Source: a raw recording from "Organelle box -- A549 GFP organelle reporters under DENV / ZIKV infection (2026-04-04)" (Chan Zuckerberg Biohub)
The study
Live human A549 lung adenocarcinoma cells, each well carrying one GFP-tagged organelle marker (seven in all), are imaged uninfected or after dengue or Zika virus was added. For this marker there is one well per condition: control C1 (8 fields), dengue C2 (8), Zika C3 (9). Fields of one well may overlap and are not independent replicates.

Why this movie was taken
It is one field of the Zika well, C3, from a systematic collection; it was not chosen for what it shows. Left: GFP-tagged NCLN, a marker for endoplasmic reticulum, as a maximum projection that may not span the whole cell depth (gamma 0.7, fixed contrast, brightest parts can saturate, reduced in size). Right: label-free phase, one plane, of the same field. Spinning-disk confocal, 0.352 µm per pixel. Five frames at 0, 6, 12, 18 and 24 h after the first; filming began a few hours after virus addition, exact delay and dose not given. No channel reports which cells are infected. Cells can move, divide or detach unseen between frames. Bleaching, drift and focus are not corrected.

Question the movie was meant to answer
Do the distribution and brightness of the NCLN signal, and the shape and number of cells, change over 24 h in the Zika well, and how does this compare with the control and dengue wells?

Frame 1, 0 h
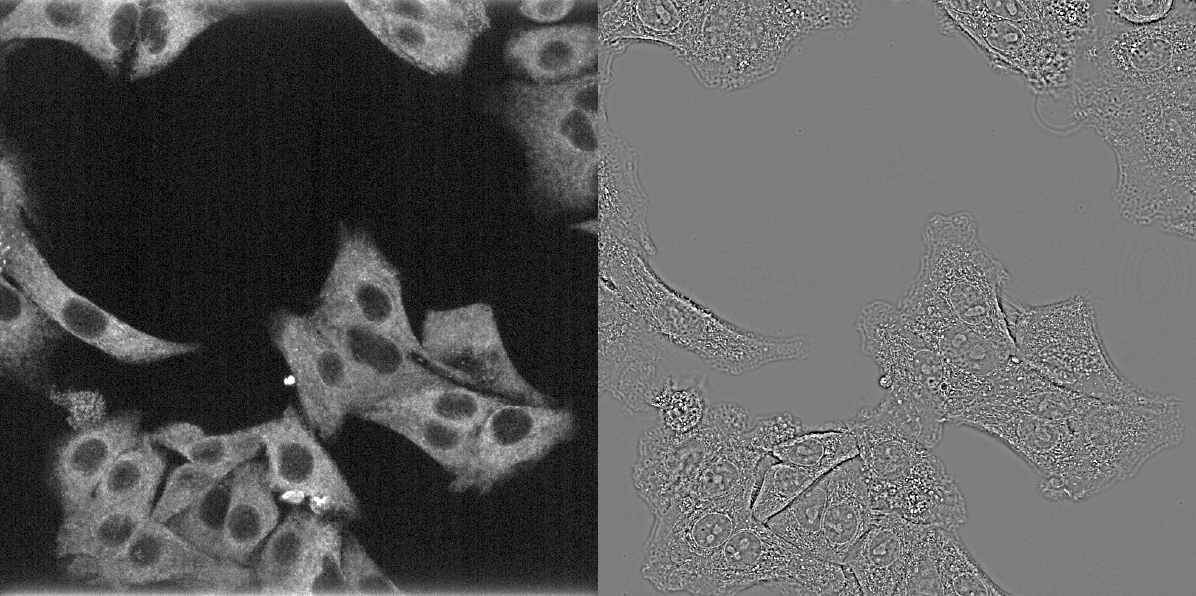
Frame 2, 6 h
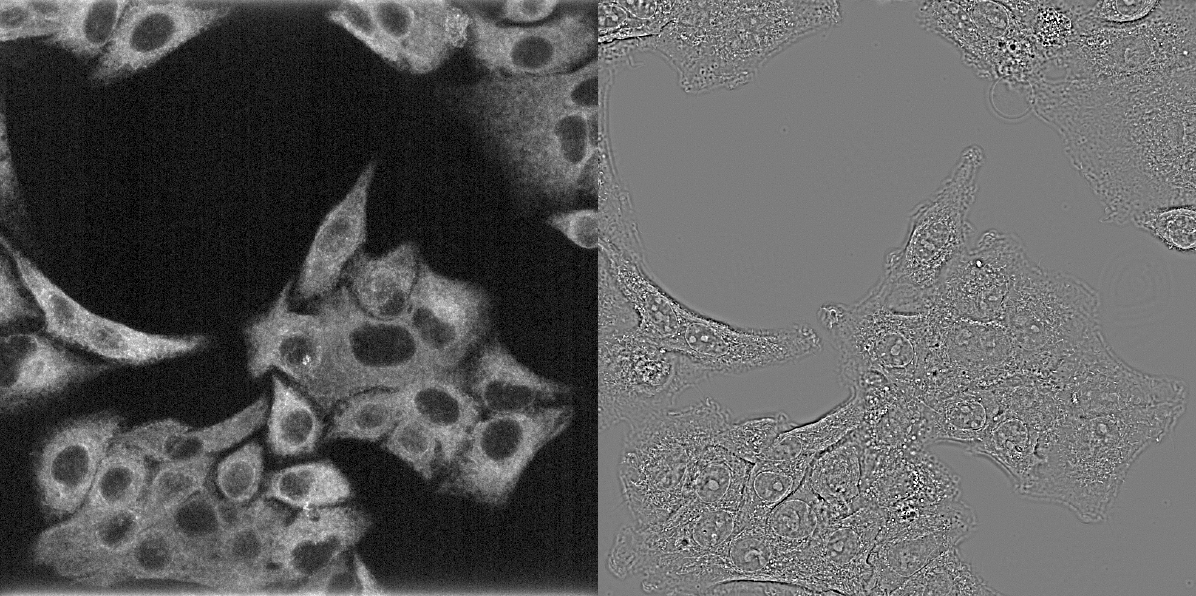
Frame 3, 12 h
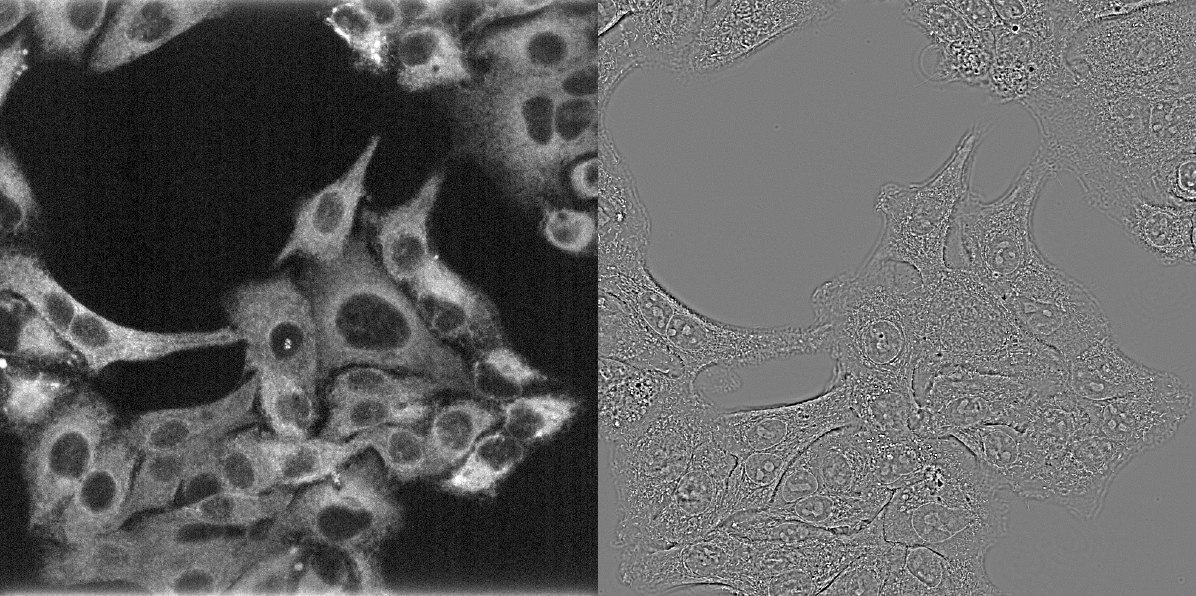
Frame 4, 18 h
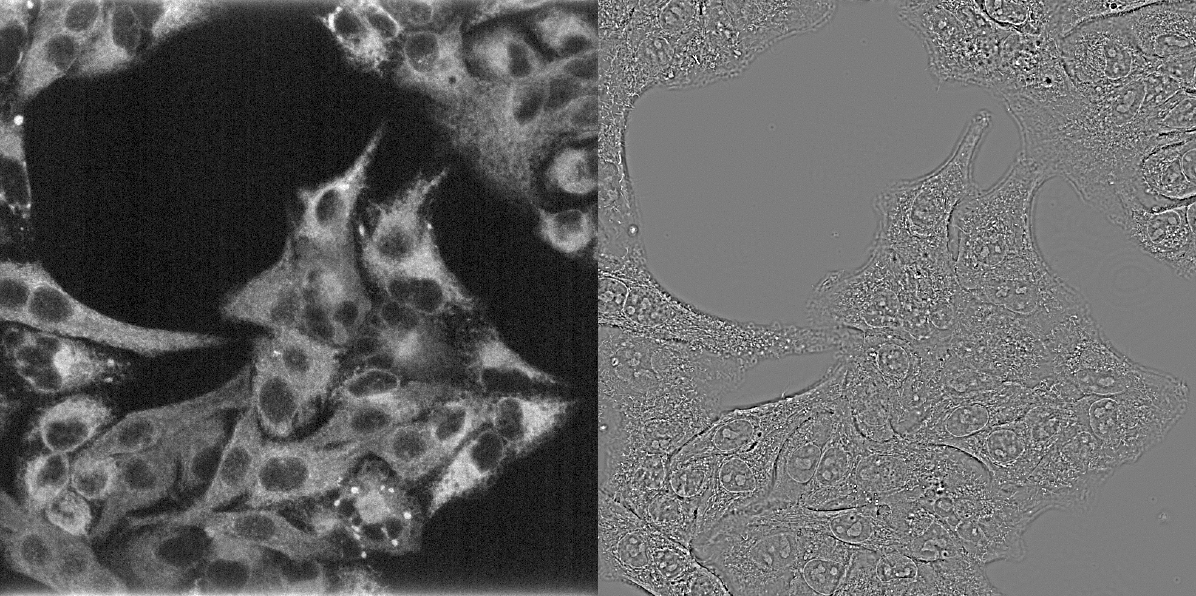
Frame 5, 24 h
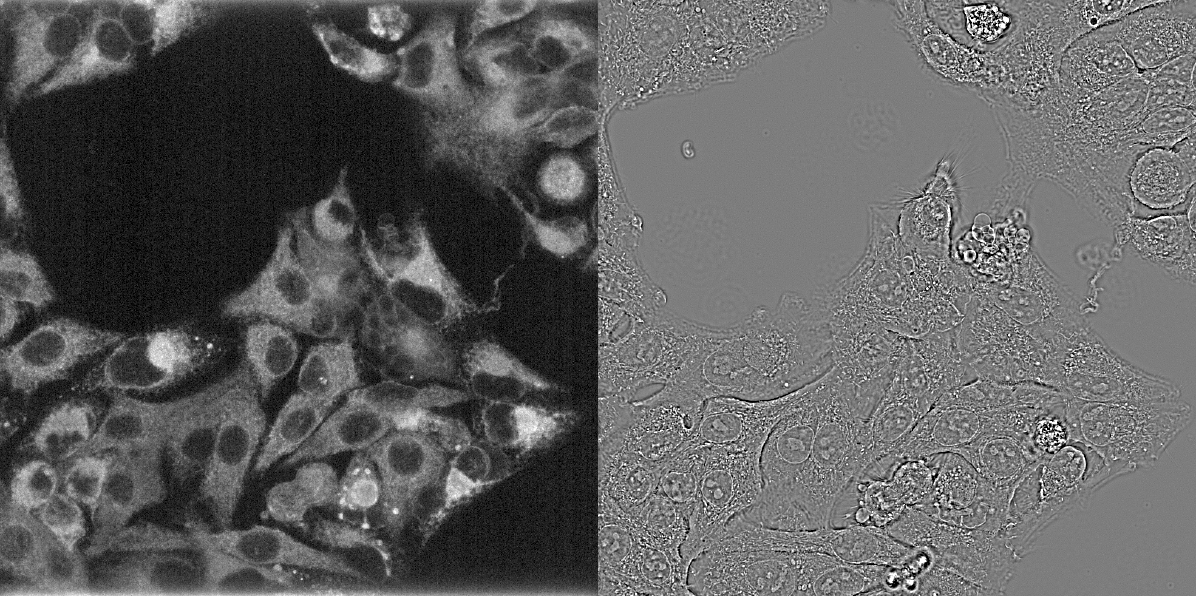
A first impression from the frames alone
A giant-nucleus cell becomes two surviving cells, each with small nuclei around a central NCLN patch. Seen: one large smooth nucleus in an even ER meshwork at 12 h. At 18 h, two dim flat cells each carry several small, round NCLN-free compartments around a soft central NCLN patch, and both are still spread at 24 h. Inference: one large cell divided on a multipolar spindle or slipped out of a failed mitosis, leaving micronuclei. The central patch may be ER gathered around a shared microtubule-organizing centre, which would make it a different kind of ER mass from the sharp one-sided ones. The overlooked points are that the two products look alike and that both survive at least one further interval. Control A549 fields also contain apparently multinucleate cells, so a viral cause is not shown.

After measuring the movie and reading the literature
Giant-nucleus cell probably splits into two many-nuclei cells
In one case, in a Zika-exposed well, a lung cancer cell with an unusually large nucleus was replaced within six hours by two flat cells, each with several small nucleus-like compartments, most likely after a faulty division, and both were still attached six hours later.

What could not be tested comes first: there is no DNA, spindle, centrosome or virus label, and no frame between 12 and 18 h. Division, small nuclei and cause are therefore inferences from one event.

Seen. One cell of the central island has the largest NCLN-free nucleus detected in its field at the first three frames: 217, 294, then 376 µm², against medians of 77-94 µm² and a largest accepted 202 µm² in five other movies. At 18 h it is gone. On the same ground lie two dim, flat cells, each with several rimmed NCLN-free compartments, a soft central patch and no ordinary single nucleus. Centre/rim ratios of 0.31-0.64 lie outside the 0.79-1.02 of noise minima. Both cells, 2 of 2, are still spread at 24 h, though the left one's compartments are then faint.

Inferred. A mitosis with gross missegregation and cleavage into two explains this best (about 70%). A multipolar spindle is one way there, not a result. Vacuoles would leave both cells without a nucleus, and one compartment looks nuclear in phase. Against: the maximum projection can merge overlapping neighbours or gaps into apparent compartments; most compartments are not clear in phase; and nuclei just to the left rise from two to three to four, so another product or an immigrant is possible.

Measurements that do not help or cut against it: the automatic finder split the giant nucleus itself into five holes and scored controls as high as this event. Hand-drawn products hold 94% of the parent's NCLN at 18 h but 81% at 24 h, and neighbours give similar single-cell totals. Compartment areas used different ray limits and fall at 24 h, so I dropped that match.

The patch persists, but its width, peak and edge overlap or touch those of one-sided ER masses in neighbours. Zika gathers ER into a perinuclear replication compartment (PMC10754076), so a separate kind of ER mass is not shown.

Repeat: 0 of 5 movies by eye, but none held an accepted nucleus as large, so this says nothing about virus.

Prior work. No paper accompanies the data. The nearest is PMC5180086: live multipolar division and micronuclei in Zika-infected neural progenitors. Zika and dengue affect HeLa spindles; non-neural nuclei were less affected elsewhere; polyploid cells also divide multipolarly without virus. What remains is a single new case of a known kind. Chromatin and centrosome markers every 5-10 min in all three wells would settle it.

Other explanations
1. Lagging bipolar division, or slippage followed by furrowing, rather than a multipolar spindle: not separable at 6 h spacing; included in the 70%. Slippage without cleavage is disfavoured by two cells with a dark gap.
2. Holes are ER vacuoles, lobes of one nucleus, gaps, or overlap of neighbours flattened by the maximum projection: about 17%. For: most compartments lack a clear phase outline; rims carry NCLN, as vacuoles would. Against: no separate main nucleus in either cell, and one compartment looks nuclear in phase. Phase silence is weak either way, since the giant nucleus itself is hard to see in phase at 12 h.
3. Unrelated cells moved in and the parent left or died: about 13%. For: neighbours moved and nuclear number rose nearby. Against: shared footprint, no giant nucleus left in the island.
4. Central patch: ER around a shared centrosome, the thickest cell centre, or the viral perinuclear replication compartment (PMC10754076). Overlap with neighbour masses leaves all three open.
5. Display artefact: saturation is below 0.04% of pixels, and noise does not reach the measured contrast; gamma alone does not create rims.

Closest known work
Nearest: PMC5180086 (opened in passages): live H2B imaging of Zika-infected neural progenitors shows multipolar division, micronuclei and loss of progeny, with controls and counts. Same outcome class; differs in cell type, label and fate.
PMC5303270 (opened in passages): Zika raises centriolar foci and multipolar spindles in HeLa and CHME-5, dengue a similar phenotype in HeLa; fixed cells, polyploid cells excluded, no ER marker.
PMC9093132 (opened in passages): Zika mitotic catastrophe with micro- and multinucleation in neural progenitors, less in U-2 OS, Vero and HEK293; speaks against a strong effect in non-neural lines.
PMC6721694 (opened in passages): heat-induced polyploid cancer cells divide multipolarly and can survive, no virus.
PMC13325660 (opened in passages): viable spontaneous multipolar mitosis, no virus.
PMC9957731 (opened in passages): polyploid giant cancer cells, multipolar endomitosis, nuclear fragmentation; endomitosis there lacks cytokinesis.
PMC10754076 (opened in passages): Zika and dengue gather ER into perinuclear main replication compartments; rival for the patch.
PMC8035210 (opened, search words gave no match; abstract seen): multinucleation blocks proliferation.
Left as new: only one instance in an ER-marked A549 field with both products followed for one further interval.

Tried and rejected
Clustered-hole search: control fields scored up to 9 against 6-7 for this event, and the finder split the single giant nucleus into 5. Compartment area sum: rejected as evidence (different ray limits, eye-placed seeds, falls from 355 to about 242 µm² at 24 h). NCLN total: kept only as compatible, because neighbours give similar values and it falls to 81% at 24 h. Patch/median ratio: the parent outline scores the same as the left product. Patch sharpness: ranges touch. Phase as nuclear test: only one compartment is clear and even the giant nucleus is faint.

